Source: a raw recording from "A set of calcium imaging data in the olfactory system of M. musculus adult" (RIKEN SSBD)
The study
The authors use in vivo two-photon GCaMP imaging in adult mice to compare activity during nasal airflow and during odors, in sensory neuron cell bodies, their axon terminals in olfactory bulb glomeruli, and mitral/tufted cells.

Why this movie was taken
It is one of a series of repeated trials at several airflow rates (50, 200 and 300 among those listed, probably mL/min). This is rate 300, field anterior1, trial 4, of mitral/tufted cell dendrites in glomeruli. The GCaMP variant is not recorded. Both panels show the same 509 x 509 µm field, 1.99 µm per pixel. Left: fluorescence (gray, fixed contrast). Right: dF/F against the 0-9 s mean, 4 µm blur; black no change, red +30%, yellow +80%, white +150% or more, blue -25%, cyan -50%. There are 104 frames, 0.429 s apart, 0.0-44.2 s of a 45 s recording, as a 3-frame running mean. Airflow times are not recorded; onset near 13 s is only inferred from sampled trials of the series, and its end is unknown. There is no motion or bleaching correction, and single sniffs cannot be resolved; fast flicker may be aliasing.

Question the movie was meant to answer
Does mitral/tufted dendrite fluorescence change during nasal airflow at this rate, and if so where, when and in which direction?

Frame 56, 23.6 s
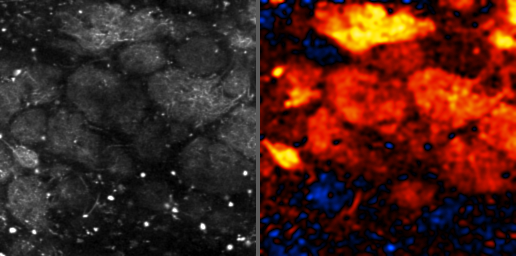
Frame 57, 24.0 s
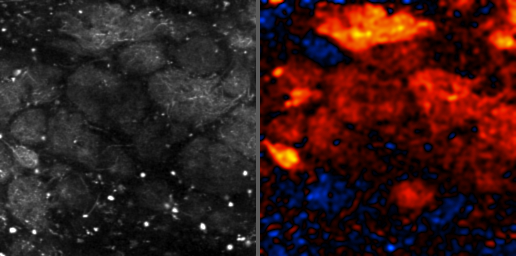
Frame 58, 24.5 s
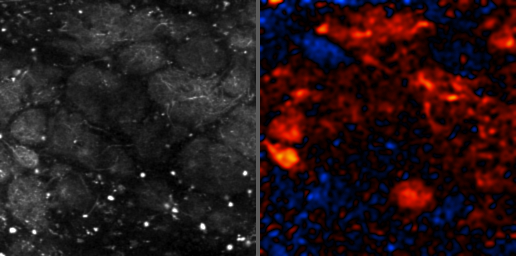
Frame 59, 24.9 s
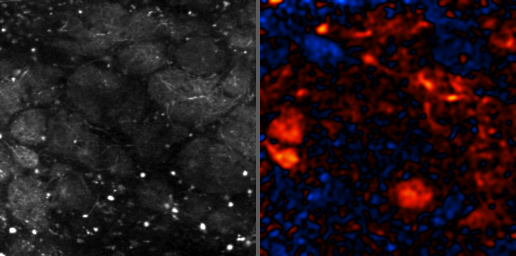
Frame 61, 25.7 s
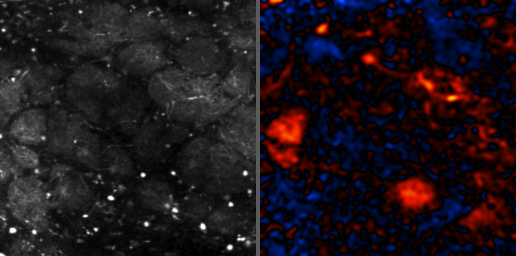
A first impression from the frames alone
A near-silent glomerulus gives a slow off response that outlasts the probable airflow. Frames: this unit stays near +5-10% on the plateau while its neighbours are strongly excited. It turns upward at 23.6 s, as the others begin to fall, climbs to about +45% near 28.8 s, and is still +15-20% at 41.6-42.5 s. The rise fills one glomerulus with a sharp edge, so residual signal or spillover from fading neighbours cannot explain it. Notes: it stayed within about 3% of its mean before airflow, and the rise recurs in the three repeats. Inference: the tufts are excited by airflow ending, through offset-driven sensory input, disinhibition or rebound. The slow ramp and long tail suggest a self-sustaining or slowly disinhibited process rather than a brief rebound. GCaMP decay cannot produce a rise.

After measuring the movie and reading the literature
One glomerulus brightens when nasal airflow probably stops
In the smell centre of a living mouse, one round cluster of output-cell dendrites stays almost quiet while air is probably flowing through the nose and brightens as its neighbours switch off, in all six trials opened of this one field, though what triggers it could not be tested.

The tests that would settle the cause are missing: no trial changes flow duration, none lacks airflow, and there are no flow or breathing traces. What follows is a pattern in one glomerulus, in one field, probably one mouse.

A glomerulus is where one receptor type's sensory axons meet the dendritic tufts of mitral and tufted cells. Most tufts here brighten near 13 s and dim together near 23.6 s. One round unit at the left border does the opposite. It sits about 5% above baseline on the plateau, departs from frame 56, reaches +54% at 28.8 s and is still +19% at 38-44 s.

It repeats in 6 of 6 trials: +45 to +53% at rate 300 (four), +39% at 200 (one), +22% at 50 (one). The step near 24 s exceeds every one of 18 pre-flow windows in each trial. The long tail holds in 5 of 5 trials at rates 200-300 but not clearly at 50.

The first reader's description needs correction. The rise has a fast step to 40% by 25.3 s, then a hump near 29 s. There is also a 16-24% bump at onset in all six trials, partly spillover.

Could processing have made it? The 3-frame mean blurs timing by about a frame but cannot create a lasting rise; the common baseline and blur cannot reverse its sign; the region was chosen from the main movie but holds in five others. Focus change is unlikely: the late image is the unit's own texture scaled up, control disks keep theirs, and bright puncta are stable.

Rate 50 is informative but narrower than it first looked. The adjacent and central neighbours were within 4% of baseline from about 19 s, yet the unit rose, so it does not mirror them. But three other regions fell at the same moment, so disinhibition from active glomeruli remains open, and the trace creeps up slightly before 23 s, as a delayed response to onset might. Hidden suppression during flow is suggested by ring correction at rates 200-300 and absent at 50.

Most likely this is a response to airflow ending (about 75%, inferred). Whether it comes from the nose, breathing or bulb circuits is untested, and a self-sustaining process is not supported. Some other units also brighten afterward, but in 4 or 5 of 6 trials, mixed at low rate.

Nearest opened paper: PMC3578271, odor OFF responses in juxtaglomerular cells, with the duration test. What is left is a whole M/T tuft doing this around airflow. The probable source, Iwata et al. 2017, could not be opened, so it may already plot this.

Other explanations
1) Spillover or residual neighbour light: rejected for the rise (opposite sign, edge profile, rate 50 with the adjacent neighbour flat); it contributes to the onset bump and plateau. 
2) Focus or motion: unlikely (<3%). Shift at most 0.3 px, puncta stable. Late image is the unit's own baseline texture multiplied 1.33-1.57 with intercept near 0 at rates 200-300 (1.13 with +0.014 at rate 50). Against: texture correlation in the unit falls to 0.86-0.92, but four of five control disks stay 0.91-0.99. 
3) Delayed response to onset at about 10.5 s: about 20%, not testable because all trials appear to have the same duration. For it: at rate 50 the trace creeps from 3% at 21.5 s to 7% at 22.8 s, before the main rise, with a half-rise at 24.42 s. 
4) Rebound from hidden suppression: ring correction gives -13 to -21% on the plateau at rates 200-300 but only -0.9% at rate 50, where the rise still occurs; the ring probably overcorrects. 
5) Disinhibition as active glomeruli fall: not excluded. The adjacent and central neighbours are not needed at rate 50, but three other regions fall then, and unseen glomeruli may too. The response grading with rate (22, 39, 45-53%) fits this and most rivals. 
6) Breathing change after flow: cannot tell. PMC3610170 reports apparent offset responses from sniff bursts in awake mice; field median late change is only +0.7 to +2.2%, so it would have to be glomerulus-specific.

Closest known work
Nearest: PMC3578271 (opened at passages): juxtaglomerular neurons with calcium OFF responses, shown by three odor durations to follow offset. Same: a glomerular-layer rise near stimulus end. Differs: single local cells, odor, and the decisive duration test, which is missing here. Left as new: a whole M/T tuft, nominal airflow rather than odor, two-phase course of 10-20 s at higher rates. 
PMC8059884 (opened at passages): slow, prolonged and suppressive glutamate and calcium signals at M/T tufts; M/T suppression usually accompanied by reduced glutamate. No airflow OFF in passages read. 
PMC13116878 (opened at passages): basal and airflow-driven glomerular activity; cites Iwata 2017 for airflow responses in about 50% of glomeruli in OSN axons and about 80% in mitral dendrites. 
PMC3027679 (opened at passages): deodorised nasal airflow on/off in rat M/T cells, 12 of 45 air-sensitive; no OFF excitation in passages read. 
PMC6597857 (opened at passages): clean-air inhalation excites or suppresses some tufted cells; small post-odor transients put down to odor clearance. 
PMC3610170 (opened at passages): sniff bursts at offset.

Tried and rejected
Rejected as explanations of the rise: spillover, lateral drift, gain or bleaching step, duplicated frames, spontaneous pre-flow fluctuation (step exceeds all 18 pre-flow windows in 6 of 6 trials). Ring subtraction as proof of hidden suppression: rejected, overcorrects. 
Withdrawn after re-check: my claim that at rate 50 no in-field activity needs to collapse; three regions fall then. Also withdrawn: post-flow excitation as a general property of several glomeruli. In other units the pattern is mixed: (155,195) exceeds its plateau late in 4 of 6 trials (all rate 300; not at 200, and 71 to 21% at 50); (220,218) dips 7-14% then rises 26-32% in 5 of 6 (at 50 +12 and +12, sd 9); (65,195) dips 6-17% then rises 6-15% in 5 of 6 (not at 50). 
Not possible: duration change, no-flow trial. Trials 300_1 and 200_4 are displaced by 3-4 px and were registered. A check returned no output and was rerun. Searches used up (a check refused).

